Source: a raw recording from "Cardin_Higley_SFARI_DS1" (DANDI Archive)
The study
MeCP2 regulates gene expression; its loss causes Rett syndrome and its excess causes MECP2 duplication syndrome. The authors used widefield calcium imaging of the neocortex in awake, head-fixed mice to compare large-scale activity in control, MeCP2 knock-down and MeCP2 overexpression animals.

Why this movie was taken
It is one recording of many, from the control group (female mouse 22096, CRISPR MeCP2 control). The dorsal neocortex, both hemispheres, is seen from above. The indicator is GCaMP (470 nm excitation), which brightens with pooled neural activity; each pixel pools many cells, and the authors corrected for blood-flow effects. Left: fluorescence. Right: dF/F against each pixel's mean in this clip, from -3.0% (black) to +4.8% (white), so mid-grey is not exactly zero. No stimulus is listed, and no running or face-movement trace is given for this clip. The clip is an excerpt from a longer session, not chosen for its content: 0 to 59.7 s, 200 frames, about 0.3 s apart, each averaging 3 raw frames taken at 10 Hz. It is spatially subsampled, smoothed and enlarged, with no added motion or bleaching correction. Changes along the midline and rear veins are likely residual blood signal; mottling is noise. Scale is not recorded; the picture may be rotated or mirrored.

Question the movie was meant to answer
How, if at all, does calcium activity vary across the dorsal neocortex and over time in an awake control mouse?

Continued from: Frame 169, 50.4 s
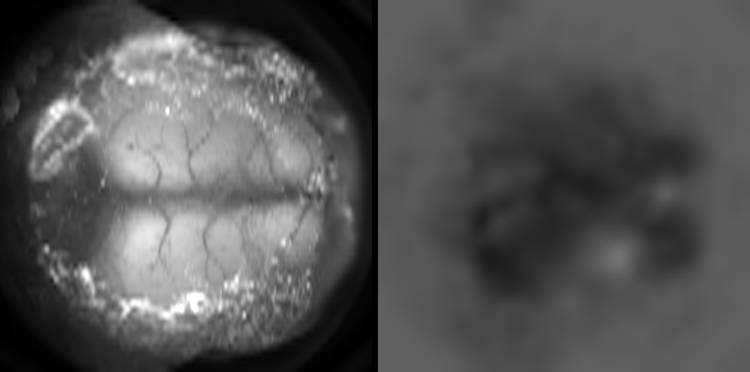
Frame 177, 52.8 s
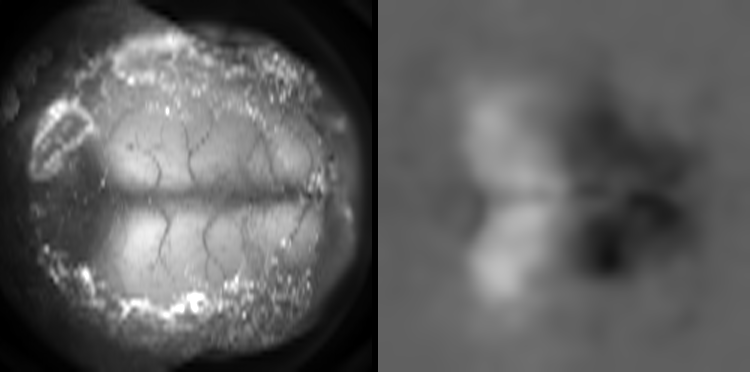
The cortex splits into an active front and a silent rear on both sides. The frontal and central pause lasts through 50.7 s, then lifts to near the mean by 51.3 s. The one-sided parietal patch is still present at 50.7 s, and the matching area of the other hemisphere is weakly up by 51.3 s. The earlier idea that this input was not shared across hemispheres now looks too strong; a delayed callosal or common drive is possible.

Rear medial and rear lateral, probably retrosplenial and visual, populations do not share this recovery and are still 1-1.5% down in most parts at 51.9 s. The same parietal patch then falls to about 2% below its mean at 52.5 s, just after frontal cortex in that hemisphere begins to rise at 52.2 s. By 52.8 s both frontal areas, probably motor, are about 2-3% up, while parietal and rear areas are down on both sides, less so opposite the patch.

These opposite changes rule out a global light or blood shift. They suggest that frontal drive rose as parietal and retrosplenial firing fell, the mirror image of 18.0 s, when the rear was active and the front silent, perhaps through thalamic gating or local inhibition.

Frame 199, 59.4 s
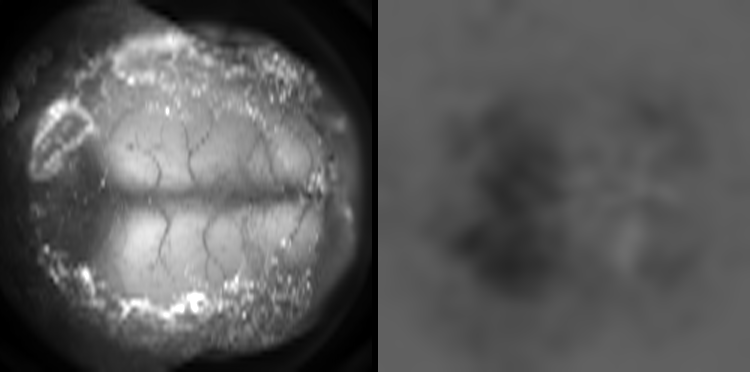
The cortex carries its frontal activation back along the midline, then settles into weak activity. At 53.1 s frontal populations on both sides peak at about 3-4% while retrosplenial and parietal areas are about 2% down. Activity then moves rearward: by 53.7 s the front has fallen to about 1% with central medial cortex rising, and by 54.0 s frontal medial and central populations are 1-2% up, with about 1% beside the midline in part of the retrosplenial cortex that was silent at 52.8 s. Rear lateral, probably visual, areas stay over 1% down. Retrosplenial neurons can thus join late, perhaps through cingulate or shared thalamic links, while visual drive stays withdrawn.

By 54.3 s the activation has mostly gone, and at 55.2-55.5 s most of the cortex is 1-2% down. One frontal area is lowest at 56.1 s and most areas are within about 1% of their mean at 57.3 s. After a medial dip at 57.9 s, central populations rise about 1% on both sides at 58.5 s as visual areas dip again, a weak version of the earlier pattern. By 59.4 s frontal populations are over 1% down while the rear is within 1% of its mean, probably through reduced shared drive, though vessel dilation could contribute.

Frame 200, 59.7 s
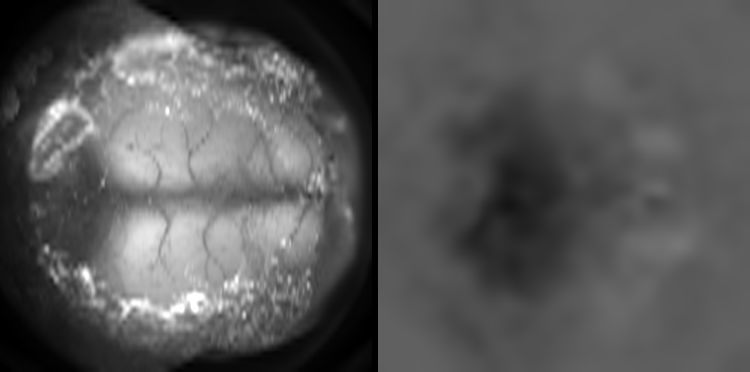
The frontal and central pause deepens a little and becomes more medial as the clip ends, while the rear stays out of it. Frontal medial populations on both sides fall by about another 0.5% in 0.3 s, to about 2% below their mean, joining the paired frontal dips into one quiet zone. This step continues the decline of the previous second at much the same pace, so it does not mark a new event. Reduced firing through inhibition or lost shared drive probably explains much of it, since the dip spreads well beyond the midline, but at this speed blood absorption could contribute too.

Paired rear patches, probably retrosplenial and visual cortex, rise to only about 0.5% above their mean. Rear populations led recovery at 30.9 s and near 45 s, so this could be an early return of drive, but the change is near the noise and no later frame can test it. The front and rear therefore end partly uncoupled, while the two hemispheres remain broadly matched.

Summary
The awake cortex alternates between synchronous activation and quiet. GCaMP reports calcium entry pooled over many neurons, and callosal and shared subcortical inputs probably keep the hemispheres matched. Area names are inferred: the end where the midline signal forks is taken as the rear.

Two brief bursts, at 1.8 s and 16.2-16.8 s, engage medial and frontal cortex but largely spare rear lateral, probably visual, areas. A third, at 18.3-21.3 s, starts at the rear while the front is still silent, and includes visual areas. A slower medial trough follows (21.9-26.7 s), where blood may contribute. Weaker bilateral activations, each lasting under a second or so, come at 10.2, 12.3, 28.8, 34.5 and 40.5 s.

From 42.6 s activity passes from rear to front, and a widespread activation peaks at 46.2-46.5 s. The rear then falls to the display floor (47.4 s), and the quiet moves forward by 48.6 s. Central cortex reactivates at 49.5 s; the front peaks at 53.1 s and its activity shifts back along the medial strip by 54.0 s. Frontal and central cortex ends quiet at 59.7 s. Arousal, movement, adaptation and inhibition are possible drivers, but none was measured.

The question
The movie answers partly. Activity clearly varies over time, from near-average (0.0 s, 17.4 s) to bursts above the display limit (16.2-16.8 s) and pauses below its floor (47.4-48.6 s). It also varies by region: the rear brightens alone at 33.9 s, falls alone at 47.4 s, and stays near its mean while frontal and central cortex quietens at 59.7 s. The hemispheres usually match, but not exactly. Many changes take under a second, which favours neuronal calcium over blood flow, although the dips that follow bursts could hold some of both. The movie cannot identify the cause without behaviour traces, confirm area borders, or show what MeCP2 does, because it is one excerpt from one control animal. In another control mouse whose wheel stayed still, brief widespread activations also recur every few seconds, so running is not required for them.

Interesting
1. Rear lateral areas stay out of, or dip during, many medial activations (1.8, 16.2, 28.8, 40.5, 49.5, 54.0 s) but join at 18.6-19.2 s. Over the clip, frontal activity follows central activity closely (correlation about 0.9), rear lateral activity much less (about 0.4), and a second clip of this animal is similar. Two brain states, with and without visual drive, could explain this. The pattern is fairly certain, the cause is not. Test: track running, whisking and pupil size, and map visual areas.

2. Activity and silence travel more often from rear to front (18.3-18.9, 42.6-43.8 and, for silence, 47.4-48.6 s), but also from front to rear along the midline (53.1-54.0 s). Corticocortical relay or staggered thalamic input could produce this. Confidence is moderate for the order and low for the route. Test: use the full 10 Hz data for lag analysis, then silence retrosplenial or frontal cortex.

3. Large areas dip together, as at 29.7 s and 47.4 s, and the dips after the first two bursts are deepest where the burst was strongest. Adaptation, active inhibition, lost excitatory drive or a vascular response to the burst could do this. The fast falls are certain, and a neuronal origin is likely. Test: combine haemodynamic reference imaging with electrodes and interneuron recordings, then compare pause rates across MeCP2 groups.

